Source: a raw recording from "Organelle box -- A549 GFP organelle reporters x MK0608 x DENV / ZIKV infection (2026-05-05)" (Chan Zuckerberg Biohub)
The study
Live A549 human lung adenocarcinoma cells carrying one GFP organelle marker and one mCherry virus reporter per well are filmed with or without infection, with MK-0608 (inhibitor of viral genome replication) or its solvent DMSO.

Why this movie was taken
It is one field of well F3, uninfected cells with 30 µM MK-0608, a drug-without-virus condition. With this marker, the archive also filmed uninfected DMSO (F2) and Zika-infected DMSO (F4) wells, 16 fields per well; fields may overlap and are not independent replicates. Top left: GFP-TOMM20 (mitochondrial outer membrane), maximum projection that may not span the whole cell depth. Top right: label-free phase, one plane. Bottom left: mCherry pAL17, a ZIKV translocation sensor; from general knowledge, such sensors sit in the endoplasmic reticulum and enter the nucleus when viral protease cuts them. Bottom right: merge, GFP green, mCherry magenta. Spinning-disk confocal; 0.353 µm per pixel; fixed contrast, gamma 0.7, brightest parts may saturate; no bleaching, drift or focus correction. Only 4 frames, 0, 6, 12 and 18 h after the first, so cells can move, divide or detach unseen. No drug-addition time is given.

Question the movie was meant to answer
In uninfected cells with MK-0608, what do the mitochondria, cell shape and number, and sensor distribution look like over 18 h, and does anything change?

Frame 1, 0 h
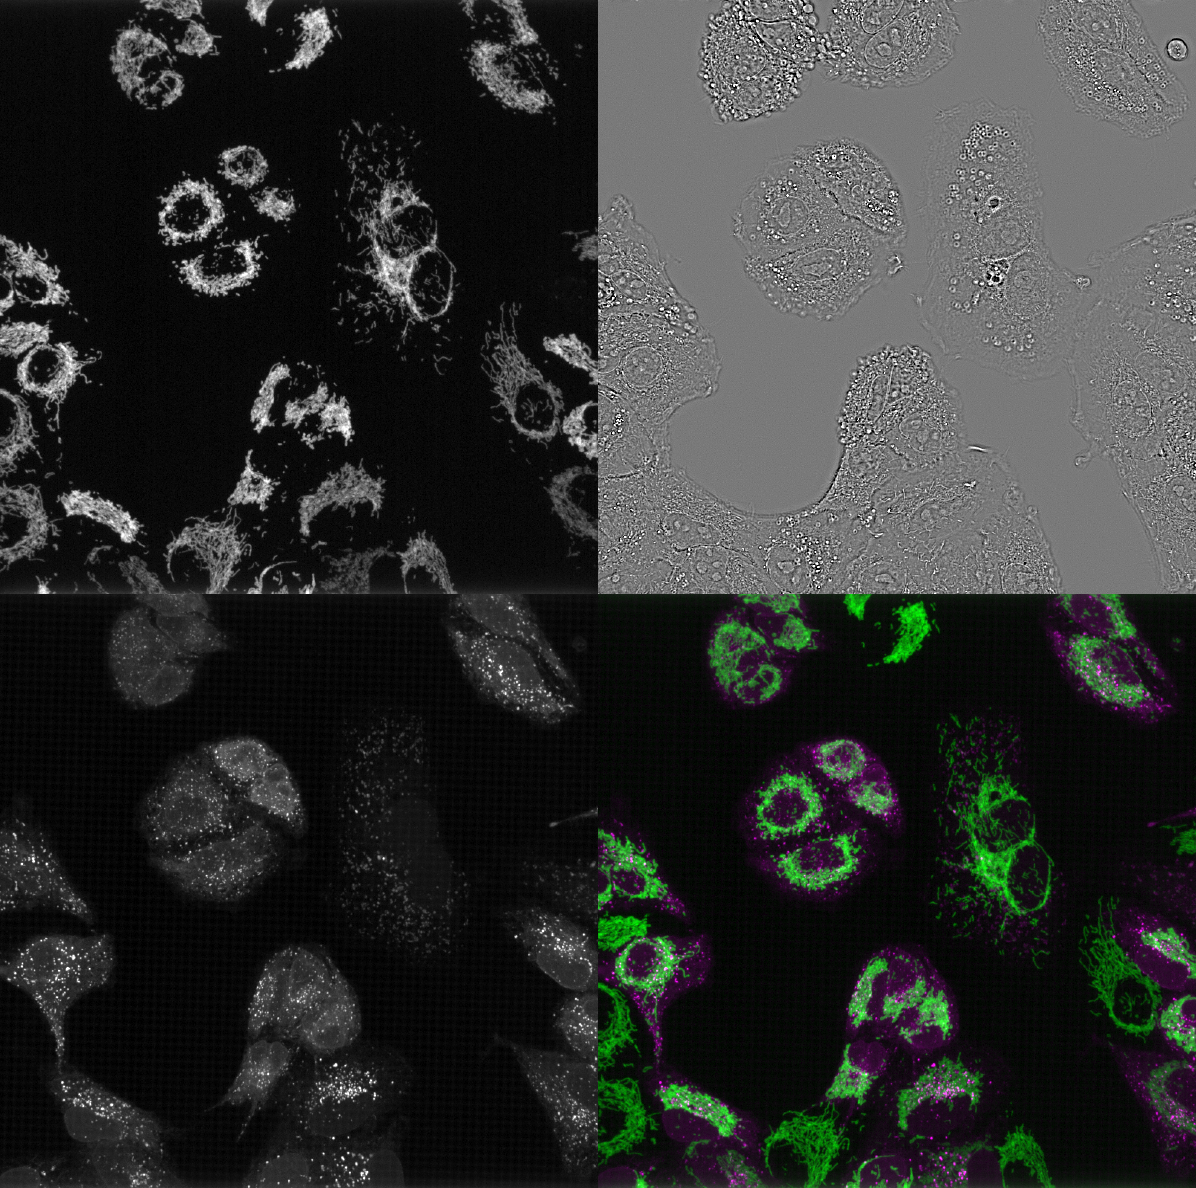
These A549 cells are epithelial-like lung cancer cells that spread in islands and, when healthy, continually fuse, divide and transport their mitochondria. GFP-TOMM20, part of the outer-membrane import complex, reports mitochondrial shape and placement, not respiration. MK-0608 is a nucleoside analogue that blocks viral RNA synthesis. Some related 2'-C-methyl nucleosides can also be used by mitochondrial RNA polymerase, so this virus-free well asks whether the drug itself disturbs the cells.

At this first time point most cells are flat and attached, with distinct nuclei and nucleoli and open substrate between islands. Their mitochondria gather around or beside the nuclei, as long filaments in some cells and dense, shorter networks in others, with no general collapse into swollen spheres. One large, thinly spread cell, apparently binucleate, stands out: its mitochondria frame two nuclei and scatter outward as short pieces, and phase shows many vesicles or droplets. It may be stressed or simply polyploid.

The sensor is uneven between cells, appearing as a diffuse haze plus bright puncta, probably lysosomal or aggregated protein. Haze also overlies several nuclei, so without virus some nuclear-region signal is baseline. Since dosing time is unknown, this is not necessarily a pre-drug state.

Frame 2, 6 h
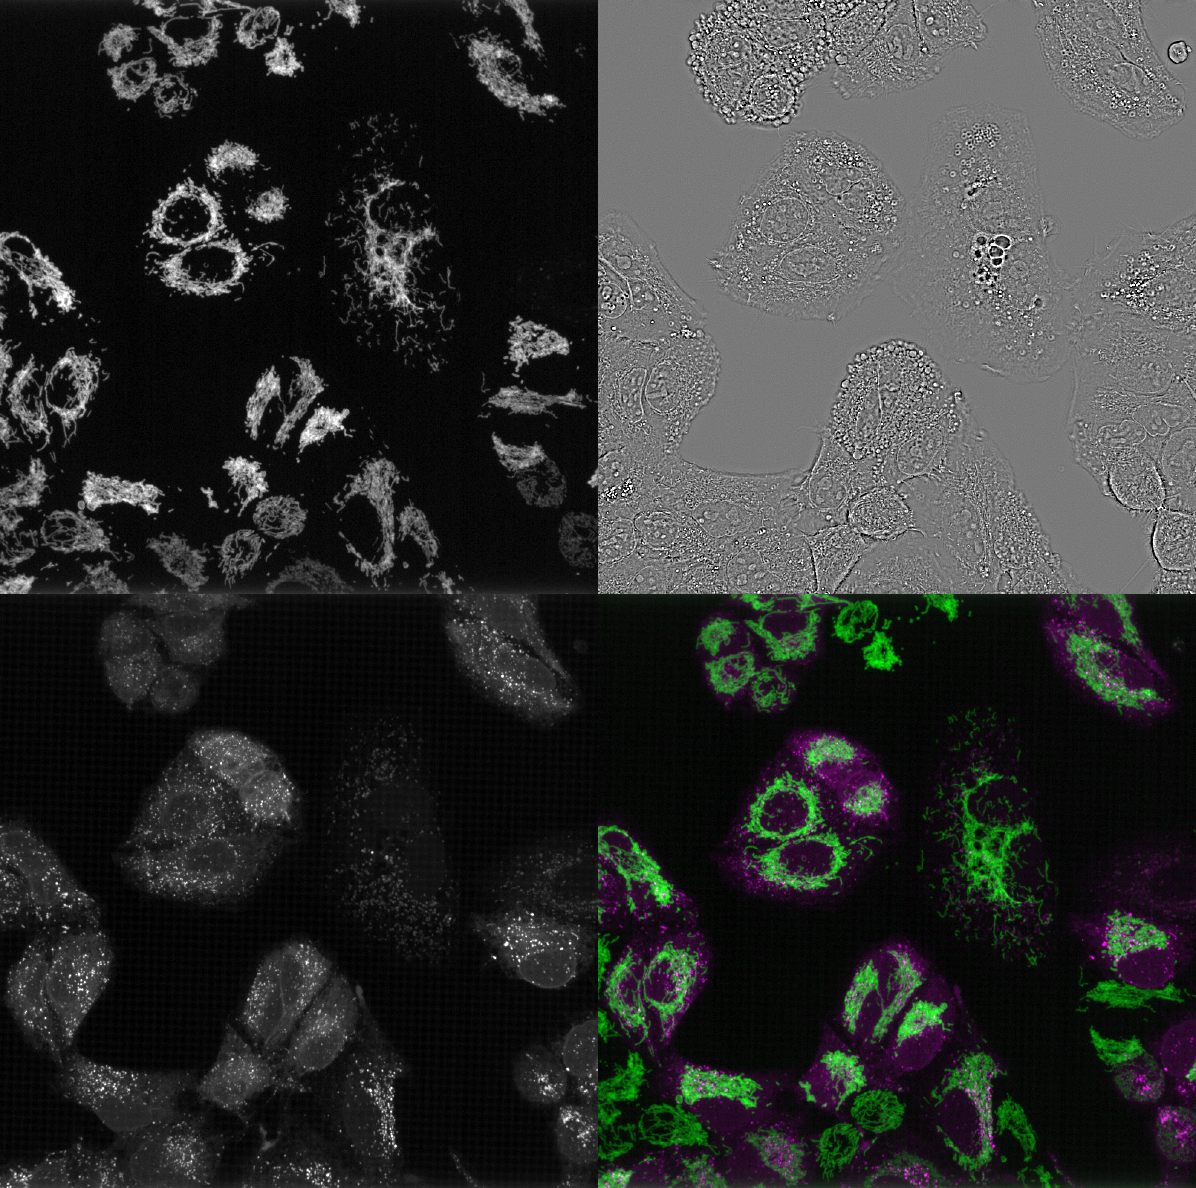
The cells are still attached, remodelling their mitochondria and probably dividing in several places. In the lower island, two compact neighbours with little sensor now hold dimmer, ball-like mitochondrial networks, and one is rounded in phase. At the right edge, two equal rounded cells, the fully visible one about 18 µm across, meet at a thin contact, with sensor puncta clustered inside. Both pairs look like daughters that have not yet respread. In the left island, where one cell had a ringed round nucleus, two nuclei now face each other across a fresh-looking boundary, each with its own mitochondria; on the right, a sensor-poor cell has likewise given way to two abutting nuclei flanked by mitochondrial bands. Mitosis itself fell between frames and migration could mimic any one pair, but four together suggest the drug is not stopping the cell cycle.

In the four-cell island, mitochondria encircle the lower nucleus more completely. Across the field the networks stay filamentous, without widespread fragmentation or swelling.

The large binucleate cell has changed most. Big vesicles now cluster near its nuclei, its mitochondria bunch around round gaps, and the frame around the lower nucleus has opened. The vesicles probably fused or swelled, yet the cell remains spread. One cell cannot implicate MK-0608.

The sensor keeps its haze and puncta, with no consistent nuclear shift.

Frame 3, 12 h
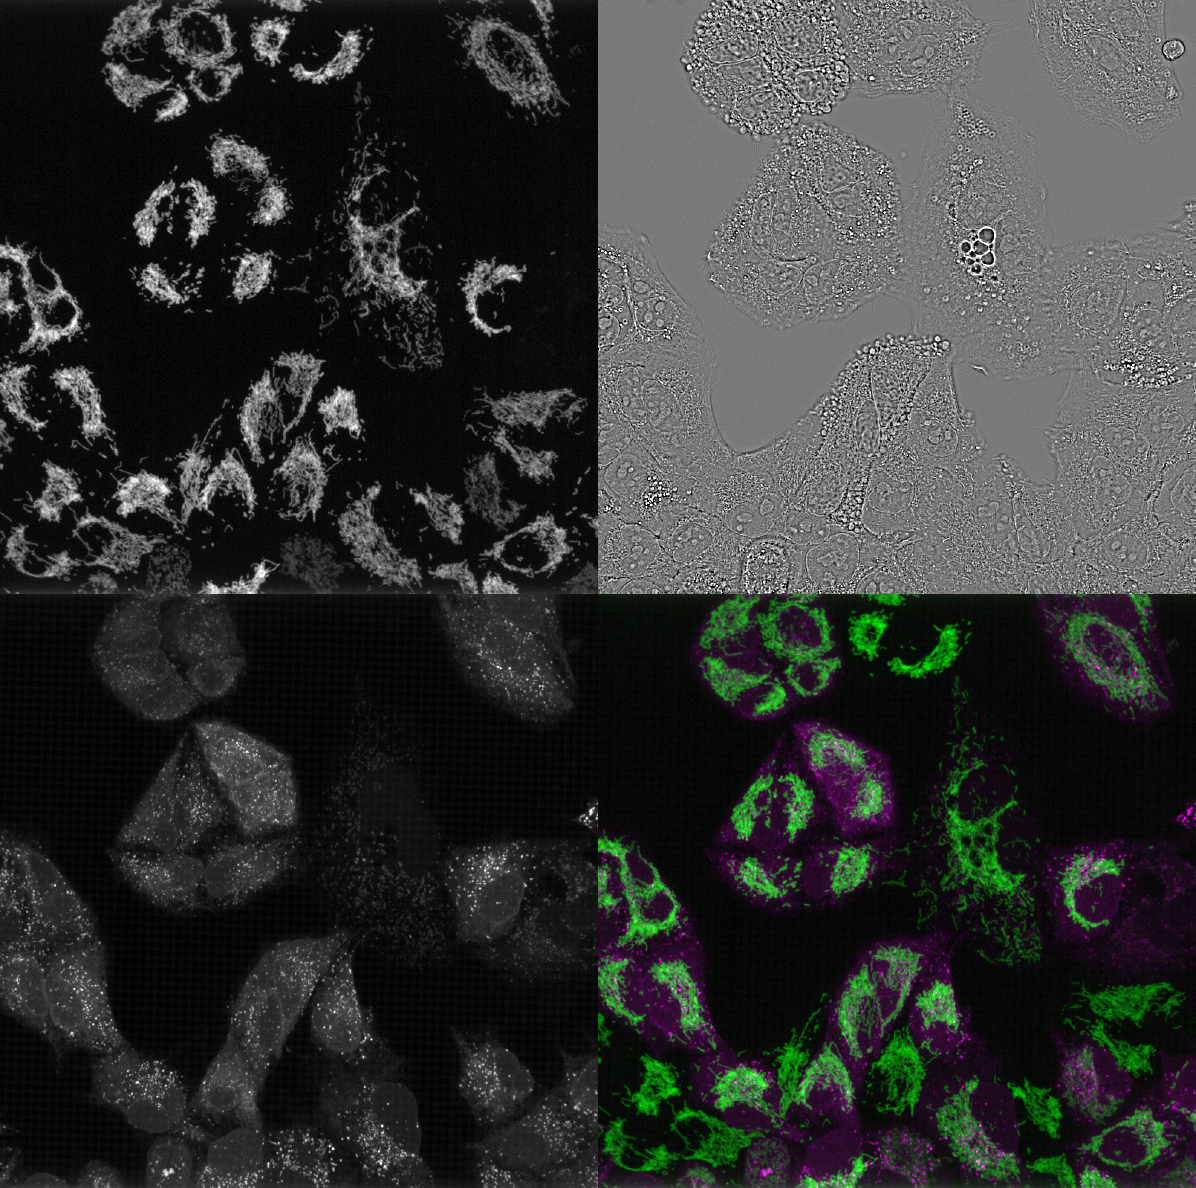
The cells keep spreading and apparently proliferating, and together they cover about a tenth more of the field than six hours earlier. In the lower island, the two ball-like networks are gone and flat cells with long filaments occupy that area; the right-edge pair is no longer rounded either. This supports the reading that they were daughters respreading, although six-hour gaps make identities uncertain. Another cell at the lower edge is now rounded, with dim, short mitochondria. It may be in or near mitosis, when mitochondria typically fragment.

In the central, formerly four-cell island, both ringed cells have probably divided. The lower ring has given way to two separate mitochondrial clusters beside two abutting nuclei in two sensor-filled territories. The upper-left ring has become two arcs on the outer sides of two nuclei, with a boundary between them in phase and unequal sensor on its two sides. Six clusters stand where four did. Elsewhere, crescents beside nuclei suggest ordinary repositioning, without general swelling or fragmentation.

The binucleate cell survives: its upper margin has narrowed to a tail and more mitochondria occupy its lower lobe. Its largest vesicles, already present, are now packed into one tighter cluster with fewer small bodies around them, consistent with some fusion.

The sensor still shows haze and puncta, with no consistent nuclear accumulation.

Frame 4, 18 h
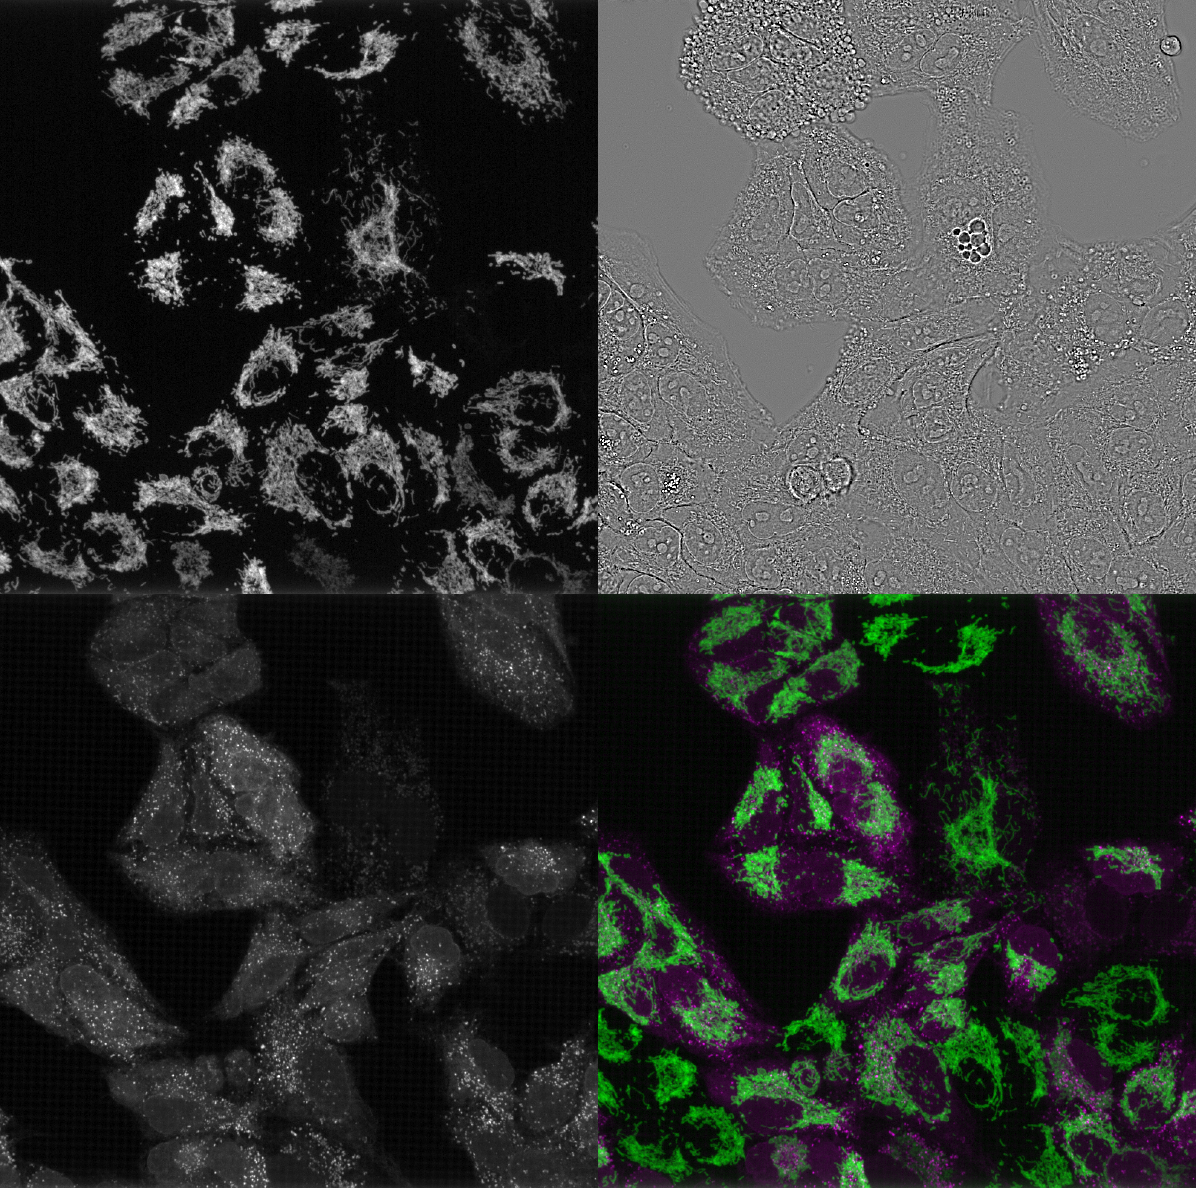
The cells keep closing the gaps: the lower island has advanced between the central island and the right-hand cells, filled a pocket of bare substrate of roughly 800 µm², and now abuts the large binucleate cell along a broad front. Spreading, migration and probably added cells could all contribute, and most mitochondria remain filamentous, without general swelling or fragmentation.

In the central island, the two upper-left daughters have drawn apart into distinct territories with sharp boundaries in phase; one is squeezed into a narrow wedge, with its mitochondria in a compact, tailed cluster. The lower pair shows no clear boundary between its two abutting nuclei, though its two mitochondrial clusters persist. The rounded cell at the lower edge is no longer rounded. A flat cell close by carries a brighter, denser network, so if this is the same cell, its earlier dimness came with rounding rather than from low marker expression.

Two small rounded bodies have appeared over the lower island, one with ring-like mitochondria. At about 12 µm across they could be new daughters or dying cells.

The binucleate cell has withdrawn its lower end and broadened above, while its vesicles stay clustered. The top-left island carries more surface droplets or blebs.

The sensor shows no consistent nuclear shift. Overt drug toxicity is not evident, but this field alone cannot exclude subtle effects.

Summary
These A549 cells live as spreading islands, and each repositions its mitochondria as it moves, spreads and divides. GFP-TOMM20 shows where those mitochondria are and how they are shaped, but not how well they respire. At 0 h the cells were attached around open substrate, with mitochondria as rings, crescents or filaments near the nuclei. By 6 h compact, rounded pairs stood in the lower island and at the right edge, and paired nuclei had replaced single ones in the left island and on the right. By 12 h spread cells with filamentous mitochondria occupied the rounded pairs' places, consistent with daughters respreading. The central island went from four mitochondrial clusters to six between 6 and 12 h, as two ringed cells probably divided, although no mitosis was unambiguously caught. By 18 h the lower island had advanced and abutted the large binucleate cell along a broad front. That cell formed large vesicles by 6 h, packed them into a tight cluster by 12 h and stayed spread. Two small rounded bodies at 18 h remain unexplained. The sensor kept its haze and puncta.

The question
The movie answers this partly. Across all four frames, most mitochondria stay filamentous or networked and shift around nuclei without general swelling or fragmentation. Cells remain attached and cover more substrate, from about 63% to 82% of the field, fastest between 6 and 12 h; cell number probably rises, but movement into the field also contributes. Two uninfected DMSO fields gained a similar 14 and 22 percentage points, and also held rounded cells. The sensor varies between cells and overlaps some nuclei from 0 h, with no consistent nuclear shift; its puncta thin slightly, as they do in DMSO. In a Zika-infected DMSO field, by contrast, many nuclei became brightly and evenly filled by 12 to 18 h. Thus no overt toxicity appears, and faint nuclear-region haze alone cannot indicate infection. The movie cannot show that MK-0608 is harmless: dosing time is unknown, respiration is unmeasured, and these few fields come from one well per condition.

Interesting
1. The binucleate cell holds a few small dark vesicles near its nuclei at 0 h and several large ones by 6 h, packed together by 12 h, while its mitochondria bend around round gaps. Many smaller vesicles farther out persist to at least 12 h, so they were not all consumed. Endolysosomal fusion or lipid-droplet growth could explain this. The change is clear, its identity unknown. LysoTracker, a lipid dye and dextran uptake, filmed every few minutes, would distinguish them.

2. Surface droplets or blebs increase on the compact top-left island but largely disappear from the lower island's crown by 18 h as it spreads. Compact DMSO islands carry similar ones, so they may be membrane reserve in crowded cells rather than drug injury. I am moderately sure of the pattern, less of its cause. A membrane dye and a death dye would test it.

3. The lower central-island territories look separated at 12 h but less clearly divided at 18 h, although two mitochondrial clusters persist. Overlapping daughters or failed cytokinesis could explain this. Confidence is low. Membrane and DNA labels with frequent imaging would decide.

